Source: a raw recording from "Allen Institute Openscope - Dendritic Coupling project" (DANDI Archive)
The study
Awake, head-fixed mice, free to run on a wheel, watch Gabor-patch sequences and natural movies whose patterns are violated in later sessions. A two-photon mesoscope records two cortical depths at once, to test whether coupling between apical dendrites and cell bodies depends on how well visual input matches predictions.

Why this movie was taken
It is one recording of many, an excerpt not chosen for what it shows. Female mouse 655042 (Cux2-CreERT2;Camk2a-tTA;Ai93, 100 days old), lateromedial visual area. Layer 2/3 pyramidal neurons express GCaMP6f, brighter when calcium rises with activity. Left panel: nominal depth 50 µm, aimed at apical dendrites (may include upper somata). Right: 150 µm, aimed at cell bodies. Bright cells can ghost at the same spot in the other panel. Blank screen 0 to 9.9 s, then regular 'rotate' Gabor sequences to 50.3 s (four 0.3 s images, then 0.3 s blank, every 1.5 s), no violations. Recorded running speed is 0 throughout. The authors motion-corrected and denoised the data; three raw frames (9.5 Hz) are averaged per frame, about 0.32 s, so single images are barely resolved. Contrast is fixed, set separately per panel. Scale not recorded; view may be rotated or mirrored.

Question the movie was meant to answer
Does fluorescence in either plane change over time or between blank screen and Gabor sequences, where, and do the planes change together?

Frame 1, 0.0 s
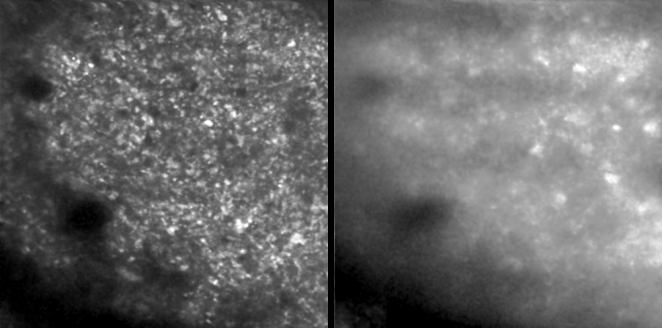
Layer 2/3 pyramidal neurons of this higher visual area send apical dendrites toward the pial surface, where branched tufts collect long-range and feedback input, while their cell bodies below receive more of the feedforward and local drive. When a neuron fires, or a dendrite depolarises strongly, calcium enters and GCaMP6f brightens within tens to hundreds of milliseconds, then fades more slowly. The experiment asks how closely tuft and soma signals track each other; here they will be compared between a blank screen and a predictable Gabor sequence.

In the shallow plane, labelled processes pack the neuropil as dense puncta and short segments, probably dendrites cut across, with a few larger patches that could be thick branches or upper somata. Round unlabelled holes are probably blood vessels; dimming at matching places in the deep plane fits the shadows they cast. The deep plane is mostly diffuse neuropil and out-of-focus fluorescence, with scattered compact bright spots that may be somata or thick dendrites, though few outlines are clear.

The mouse is still, and the screen is blank, so this is spontaneous baseline. A single frame cannot separate active neurons from those that simply express more GCaMP6f.

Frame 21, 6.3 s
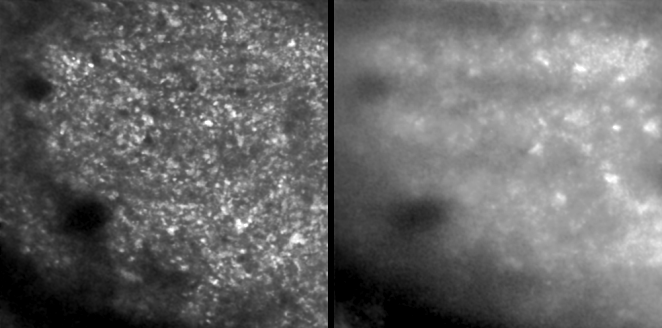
The network stays near its resting level: with a blank screen and a still mouse, neither plane shows a clear calcium transient. The bright puncta in the tuft layer and the compact spots below keep almost the same brightness throughout. GCaMP6f usually fades within about a second after brief firing, so six steady seconds point to high resting fluorescence, from strong expression or a favourable position in focus, rather than bursts of activity. Sustained firing is less likely but not excluded.

Layer 2/3 pyramidal neurons are known to fire sparsely, so a quiet field is expected, though single spikes or brief local dendritic events could be lost in the averaging and denoising.

A few deep patches become slightly more distinct, and a faint thin process emerges in the shallow plane. Fine detail reshapes like this over several seconds even in plain background, as expected of residual noise smoothed over time by the denoising. Such changes are therefore not good evidence of activity, of tissue movement or of tuft-soma coupling.

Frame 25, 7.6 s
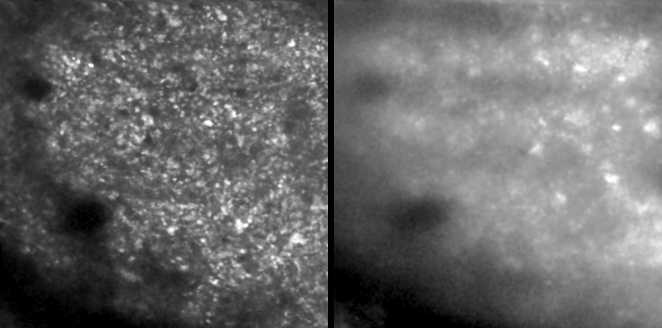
Individual neurons remain at rest in front of the blank screen, but the diffuse neuropil brightens slightly in both planes at once, between 7.0 and 7.3 s. Within this one image step recorded fluorescence rises by about 0.7% in the deep plane and 0.3% in the tuft layer, then stays up to 7.6 s. The rise spreads across the labelled neuropil and spares the large vessel and its shadow, which fits a weak, widespread calcium rise in many processes better than a change in one cell. A change in blood volume or in the recording itself is not excluded.

The compact deep spots, the wedge-shaped patch and the shallow puncta keep their shape and show no transient of their own. A strong burst in a well-focused soma or thick dendrite would probably have lasted into at least one or two of these averaged images, so large local events are unlikely, though not single spikes.

The shared rise comes more than two seconds before the first Gabor, so it is spontaneous. Because out-of-focus and neuropil fluorescence mixes many cells and can leak between planes, it does not show tuft-soma coupling.

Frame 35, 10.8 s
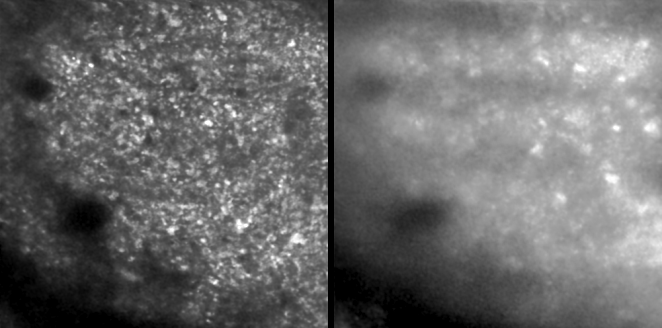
The Gabor sequence starts during this interval, at 9.9 s, but no visible cell or process shows an onset response in either plane. Through about 0.9 s of patterned input, the compact deep spots, the wedge-shaped patch and the shallow puncta keep their blank-screen brightness. The diffuse neuropil brightens gently after onset, by about 0.6% in the deep plane and 0.3% in the tuft layer by 10.8 s. It made a similar brief rise in both planes at 8.5 to 8.9 s, with the screen still blank, so the later one cannot be assigned to the stimulus.

Visual signals typically reach mouse higher visual areas within roughly 100 ms, and GCaMP6f rises soon afterward, so a strong, widespread response should probably have begun to show by now. Its absence argues against a large synchronous population response, but not against a few spikes in scattered neurons or weak input to their tufts. Layer 2/3 excitatory cells are often selective as well as sparse, so these first patches may simply miss the receptive fields or preferred orientations of the visible cells.

The two planes share these small swings, but without a local transient tuft-soma coupling remains untested.

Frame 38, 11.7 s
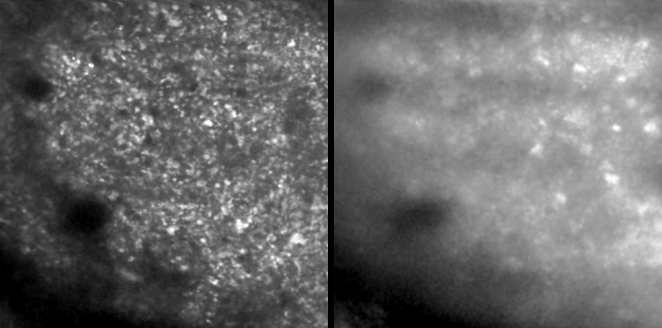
The visible neurons remain near their resting calcium level through the first full sequence cycle. Going by the stated timing, the fourth image ends and the 0.3 s blank passes at about 11.1 to 11.4 s, then the second sequence begins. In the deep plane, the compact bright spots, the thin process between them and the granular patch keep their shape and brightness, and the shallow puncta show no clear transient either. The diffuse neuropil in both planes settles back by 11.7 s, losing about 0.6% in the deep plane and less in the tuft layer, so the slight rise around onset was brief and was not renewed when the second sequence began.

All four images have now been shown once, so waiting for a later image no longer explains the silence. The visible cells probably did not fire strongly to this sequence, whether from mismatched receptive fields or orientation preference, or from sparse, variable responses. Weak or brief tuft signals could still be hidden. Neither the image offset nor the restart evokes a visible response in an identifiable structure, so coupling remains untested.

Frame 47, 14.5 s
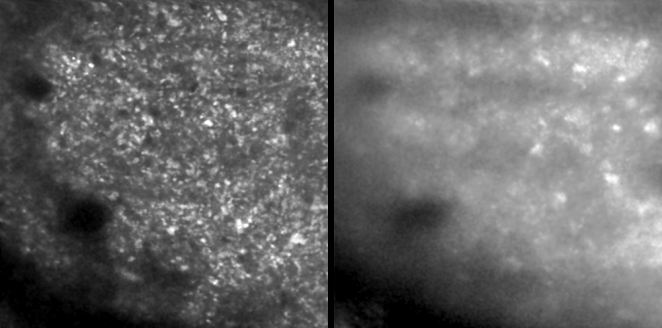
The visible neurons stay near their resting calcium level as the sequence repeats; by the stated timing, the second and third cycles finish by about 14.4 s and a fourth begins. In the deep plane, the compact spots, including the bright one at the head of the wedge-shaped patch, hold their shape and relative brightness, and the shallow puncta show no lasting rise. Small changes in the diffuse neuropil are no larger than its flicker.

Repetition therefore neither recruits visible cells nor builds up a calcium signal from one cycle to the next. Predictive-coding models propose that expected input is suppressed, but that cannot be inferred here: the first cycle also evoked no visible response, so there is nothing from which to measure a decline. Poorly matched receptive fields or sparse, unreliable firing remain simpler explanations. Weak responses might emerge only by averaging many cycles, and coupling is still untested.

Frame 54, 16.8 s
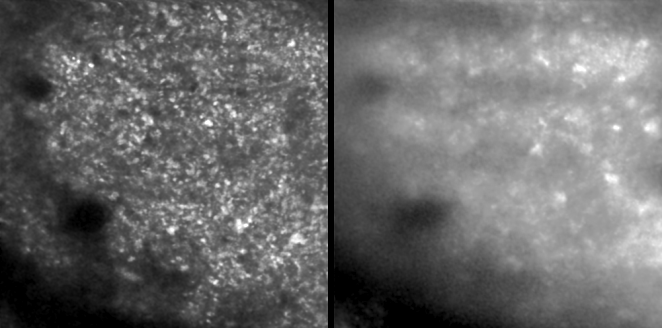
The visible neurons again stay near resting calcium. By the stated timing, this interval spans nearly all of the fourth sequence, its blank and about the first three images of the fifth, yet no structure in either plane shows a sustained rise. In the deep plane, the compact spots hold their brightness. The thin processes among them look slightly crisper in some images, but this comes and goes without clear brightening of the adjoining spots, so small focus or noise differences are more likely than dendritic calcium entry. The shallow puncta and larger patches are equally steady.

Silence through more than four cycles makes a strong response on every cycle unlikely in these structures, although rare responses on occasional cycles remain possible. It does not show that the tufts receive no input: subthreshold synaptic drive can change membrane voltage with little calcium entry that GCaMP6f would detect. Shared flatness is not evidence of tuft–soma coupling.

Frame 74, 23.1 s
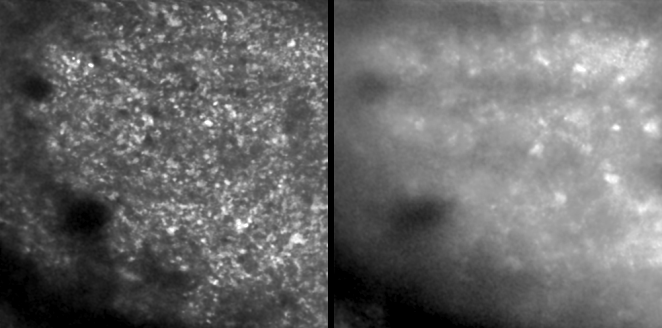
The visible neurons still show no clear calcium transient as the Gabor sequence runs, by the stated timing, from late in the fifth cycle to the end of the ninth. The brightest deep spots and the shallow puncta stay close to their earlier brightness, so any strong response would have to be occasional or brief. The diffuse neuropil of both planes wanders slowly, by well under 1%, without repeating at each cycle.

What changes otherwise is fine detail. In the deep plane, a patch above the thin processes goes from elongated to rounder, with a fine point at its edge, and stays that way for several seconds, while the thin processes between the compact spots hardly change in contrast. Calcium entry after brief firing should brighten a structure and then decay within about a second. A slow reshaping at nearly constant brightness fits smoothed residual noise better, since plain background reshapes on the same time scale. Nothing here requires the tissue to have moved, although a very small depth shift or weak local activity cannot be excluded. The change gives no evidence of a stimulus response or of tuft-soma coupling.

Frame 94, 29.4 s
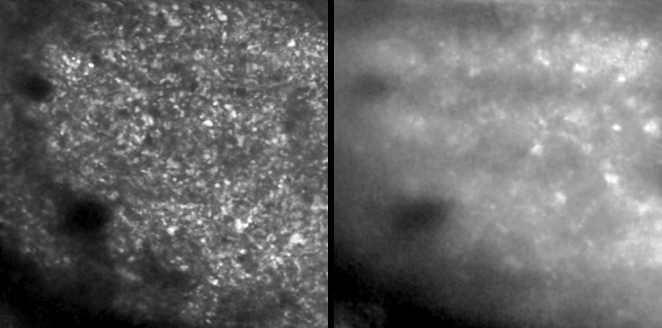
The visible neurons show no clear calcium transient as the sequence runs, by the stated timing, from the blank ending the ninth cycle to the end of the thirteenth. The bright deep spots and larger shallow patches stay near their earlier brightness, without a rise and decay.

In the deep plane, the thin arching process between two compact spots gains contrast gradually, by about 15% from 23.1 to 29.4 s, while a few faint rounded patches nearby look softer. The gain spans more than four sequences and their blanks, far slower than a GCaMP6f transient after brief firing. Stretches of background without a process drift in contrast by similar amounts, so smoothed noise can explain most of it; weak sustained calcium or a slight change of focus cannot be excluded.

In the shallow plane, a faint thin process stands out more and some puncta soften, but such local changes show no match with those at the same places below. They are therefore not a shared tuft-soma signal, nor clear evidence that the tissue moved. Only the diffuse fluorescence drifts together in the two planes, by about half a percent.

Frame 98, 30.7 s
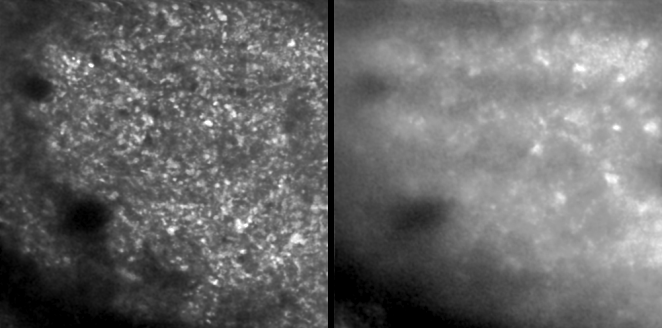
The visible neurons stay near resting calcium through what is, by the stated timing, the four images of the fourteenth sequence and the start of its blank. In the deep plane, the bright spot at the head of the wedge-shaped patch, the thin processes and the other compact spots keep their shape from image to image, and the shallow puncta and larger patches are equally steady.

The diffuse neuropil dims slightly in both planes together, by about 0.7% in the deep plane and 0.3% in the tuft layer by 30.7 s. A fall this small and widespread could be a lull in background activity across many fine processes, or a change in blood volume, and the signal cannot separate them. It is not the brightening expected if the images drove the population.

The deep plane's high diffuse background also limits what the silence of single structures means: out-of-focus and neuropil fluorescence probably dilutes the contrast of a small somatic transient, so strong responses are easier to exclude than weak ones. Tuft-soma coupling remains untested, because the shared dimming belongs to mixed neuropil rather than to identified cells.

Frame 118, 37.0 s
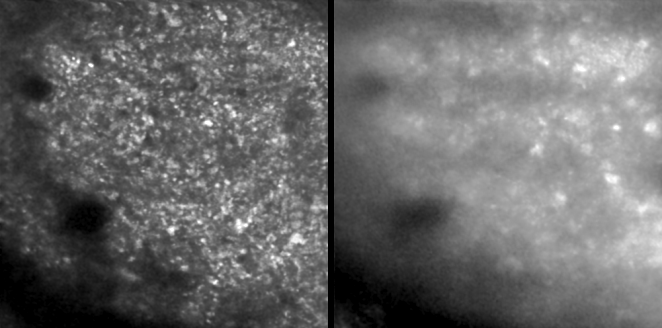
The visible neurons show no clear calcium transient as the sequence runs, by the stated timing, from the blank ending the fourteenth cycle to the start of the nineteenth. The brightest deep spots and the shallow puncta and larger patches stay close to their earlier brightness. The diffuse neuropil of the deep plane reaches a brief low at about 31.0 s and recovers by about 32.3 s, a swing of well under 1% that the tuft layer follows more weakly.

In the deep plane, the thin arching process between two compact spots loses contrast gradually, by about a fifth from 30.7 to 37.0 s, while the shorter process running up from one of those spots gains slightly. Neighbouring processes thus change in opposite directions over several seconds and across four sequences, with no rise and decay. Background without processes varies almost as much, so smoothed noise is a sufficient explanation for most of the change; neither activity nor movement of the tissue has to be assumed. The fading follows neither images nor blanks. Tuft-soma coupling remains untested.

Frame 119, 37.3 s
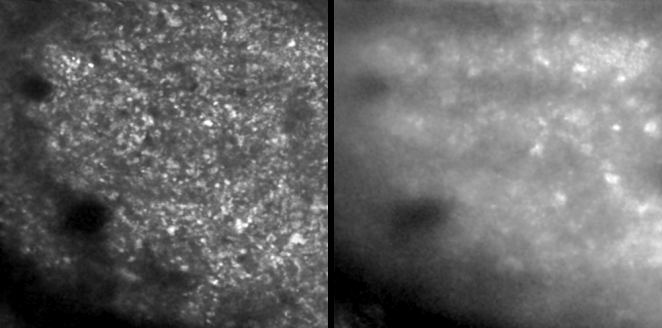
The visible neurons stay near resting calcium as, by the stated timing, the first image of the nineteenth sequence gives way to the second. In the deep plane, the bright spot at the head of the wedge-shaped patch, the other compact spots and the faint rounded patches, possibly somata, hold their shape, and the thin arching process remains faint. The shallow puncta and larger patches are equally steady. The diffuse neuropil dims by only about 0.2 to 0.3% in both planes, close to the change usual between neighbouring images.

A third of a second is long enough for GCaMP6f to begin reporting a strong burst, but only about one averaged image is available here, so a weak or late response could be missed. The step from the blank into a new sequence therefore evokes no visible brightening in either plane, as at earlier restarts, and tuft-soma coupling remains untested.

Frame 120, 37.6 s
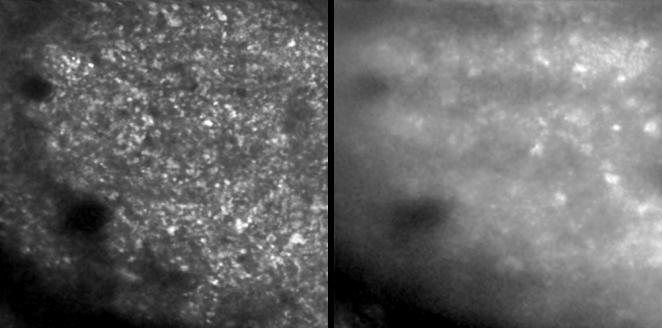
The diffuse neuropil dims abruptly in both planes as, by the stated timing, the second image of the nineteenth sequence gives way to the third. In this single step recorded fluorescence falls by about 0.7% in the deep plane and 0.3% in the tuft layer, over most of the labelled tissue but not in the vessel shadow. A sudden lull in background activity of many fine processes could do this; a brief change in blood volume or in the recording is not excluded. Eighteen earlier sequences passed this same point without a matching drop, so the image itself is an unlikely cause.

The bright spot at the head of the wedge-shaped patch, the other compact deep spots and the shallow puncta keep their shape and show no transient of their own. About 0.7 s has now passed since the sequence restarted, enough for GCaMP6f to report strong firing evoked by the first image, so a large late response to it now looks unlikely in these structures. The shared dimming is a property of mixed neuropil fluorescence, so tuft-soma coupling remains untested.

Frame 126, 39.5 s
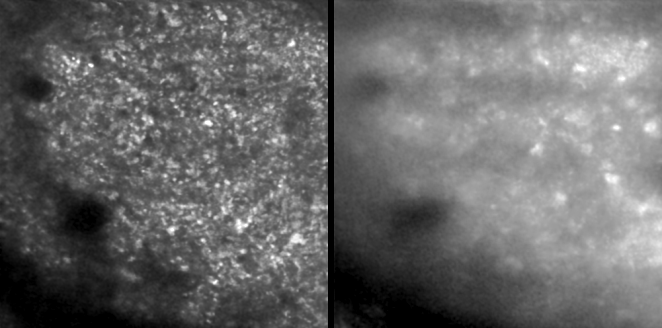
The diffuse neuropil recovers from its dimming in the deep plane but stays low in the tuft layer as, by the stated timing, the nineteenth sequence finishes, its blank passes and the twentieth runs into its fourth image. Deep fluorescence reaches its low at 37.9 s and regains about 0.8% by 39.5 s; shallow fluorescence regains only about 0.1 to 0.2%. The planes therefore share the sudden drop without sharing all of the recovery, so the change is not a simple common scaling of both signals.

The bright spot at the head of the wedge-shaped patch, the other compact deep spots and the shallow puncta show no rise and decay. A strong delayed response to the nineteenth sequence, or to the restart at about 38.4 s, is unlikely in these structures.

One round deep spot at the end of the thin arching process has lost its bright centre, leaving a darker middle. GCaMP6f is normally excluded from the nucleus, so this hints at a soma, but the spot had a bright centre earlier. The hint is therefore weak, and the darker middle may be a noise-level change in fine detail. Without a local transient, coupling remains untested.

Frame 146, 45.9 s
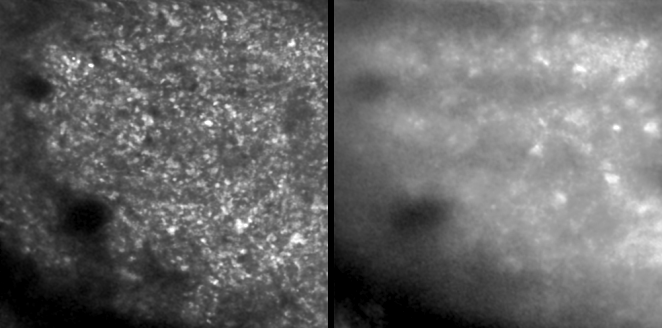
The visible neurons stay near resting calcium as, by the stated timing, the twentieth sequence ends, four more pass and the twenty-fifth begins. The brightest deep spots and the shallow puncta show no rise and decay, so predictable input still evokes no visible response in single structures of either plane. The diffuse neuropil dips to a shared low at about 40.5 to 40.8 s, then brightens slowly by about 0.7% in both planes by 45.9 s, too gradually to follow individual images.

In the deep plane, a thin, beaded process arching between two compact spots is faintest at about 41 to 42 s and becomes easier to trace by about 43 s, remaining so to 45.9 s. It is not new: its contrast returns to about the level it had on the blank screen. Its beaded course fits a fine dendrite or an axon seen by resting GCaMP6f. Calcium entry from brief firing would probably have faded within about a second, and background varies almost as much, so residual noise explains the change at least as well as activity or a change of focus. With no transient to compare, tuft-soma coupling remains untested.

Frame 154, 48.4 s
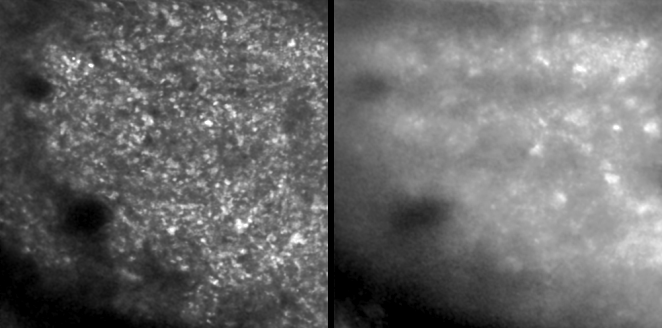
The diffuse neuropil begins to brighten in both planes at the end of this interval as, by the stated timing, the twenty-fifth sequence and its blank finish and the twenty-sixth reaches its fourth image. From 48.1 to 48.4 s deep fluorescence rises by about 0.8% and the tuft layer by about 0.3%, across most of the labelled tissue. A weak, synchronous calcium rise in many fine processes could do this, but a shared change in the recording or in blood volume is not excluded. The previous sequence evoked no such rise at this point, so the image alone does not explain it.

The compact deep spots and the shallow puncta show no transient of their own beyond this shared change.

In the deep plane, the beaded process stays traceable between the compact spots and gains some contrast. It has now been visible for more than five seconds, across several sequences and blanks, which favours a fine dendrite or axon seen by its resting GCaMP6f over a brief calcium event. A fainter process also runs from the compact spot near one end, so that spot may be a branch point or part of a soma, though continuity is not certain. Tuft-soma coupling remains untested.

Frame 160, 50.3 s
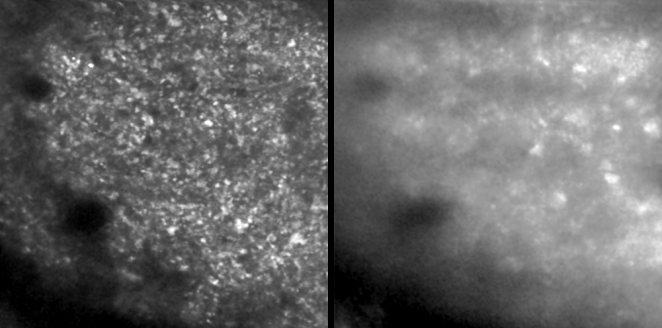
The neuropil completes a brief, shared brightening that peaks at 48.7 s and is largely over by 49.3 s. Deep fluorescence stands about 1.5% above its level just before the event and the tuft layer about 0.4%. Rise and fall together take about a second, which fits GCaMP6f reporting a short synchronous rise in many fine processes. The vessel and its shadow do not brighten, and the two planes change by unequal fractions, so a uniform change in the light is less likely, though not excluded. The event comes during the twenty-sixth sequence, but no rise follows at the same point of the twenty-seventh.

The compact deep spots and the shallow puncta show no separate rise and decay. The beaded deep process remains traceable, which favours resting GCaMP6f in a fine dendrite or axon.

Over about 40 seconds of sequences, then, no identifiable structure responds. The cells were probably poorly matched to these patches or firing sparsely; with no early response to decline, suppression of expected input cannot be inferred. The planes do change together, but only as weak, diffuse swings that mix many processes and may include light shared between planes. Tuft-soma coupling remains untested.

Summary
Layer 2/3 pyramidal neurons combine feedback and long-range input on their superficial tufts with more local and feedforward drive near their somata. Spikes and strong dendritic depolarisation let calcium in, which GCaMP6f reports as a rise followed by a decay. No identifiable spot, process or punctum showed such a transient during the blank screen (0 to 9.9 s), at sequence onset (10.8 and 11.7 s) or through about 27 regular cycles to 50.3 s. Shallow puncta and compact deep spots kept nearly constant brightness, probably resting fluorescence. What changed was the diffuse neuropil, in both planes at once and by about 1% or less for most of the time: a step up at 7.0 to 7.3 s on the blank screen, a step down at 37.3 to 37.6 s, and a brief flash peaking at 48.7 s (about 1.5% deep, 0.4% shallow). These could be weak synchronous calcium changes in many fine processes, but blood volume or recording changes are not excluded. Fine deep processes and patches also reshaped over several seconds, no more than expected of smoothed noise. Sparse firing or poorly matched receptive fields could explain the silence; suppression of expected input cannot be inferred.

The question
The movie answers this partly. Average fluorescence barely differs between blank screen and Gabor sequences (under 0.2% in either plane), and it does not follow the 1.5 s cycle. It does change over time: small, widespread swings run through the labelled neuropil, and the two planes follow each other closely from image to image (correlation about 0.87), the deep plane changing more. A slight rise after onset, at 9.8 to 10.8 s, resembles one at 8.5 to 8.9 s on the blank screen. Local detail does not change together in the two planes. The shared swings are mixed neuropil and may include out-of-focus or leaked light, so they do not measure tuft-soma coupling, which is not answered. Silence of single structures excludes strong responses better than weak ones: in typical population imaging of layer 2/3 cells, often under 10% of single spikes are detected (PMC8060029).

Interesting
1. A brief brightening crosses both planes at 48.7 s. It could be a synchronous neuropil calcium event, perhaps tied to arousal (low to moderate confidence). It spares the vessel, but only a calcium-independent label, pupil and body video, and the unaveraged traces could separate activity from blood or instrument changes. Epileptiform events were reported in one of seven Cux2;Camk2a-tTA;Ai93 mice, as large, brief flashes recurring every few seconds (PMC5604087); a lone event of about 1% does not resemble them, though under a minute of data cannot rule them out.

2. The silence may belong to this field or state. In the same mouse two days earlier, running before the same kind of sequence, deep cell bodies were clearly outlined and some brightened more than twofold. Here few outlines are clear and the mouse is still. I am moderately sure that poor visibility of somata contributes; matching depth and running in the same field would test it.

3. A beaded deep process fades and returns near the same compact spots. It is probably a fine dendrite or axon, and its changes are close to noise, so neither activity nor tissue movement is needed to explain them (moderate confidence). A depth stack and raw, undenoised frames would decide.

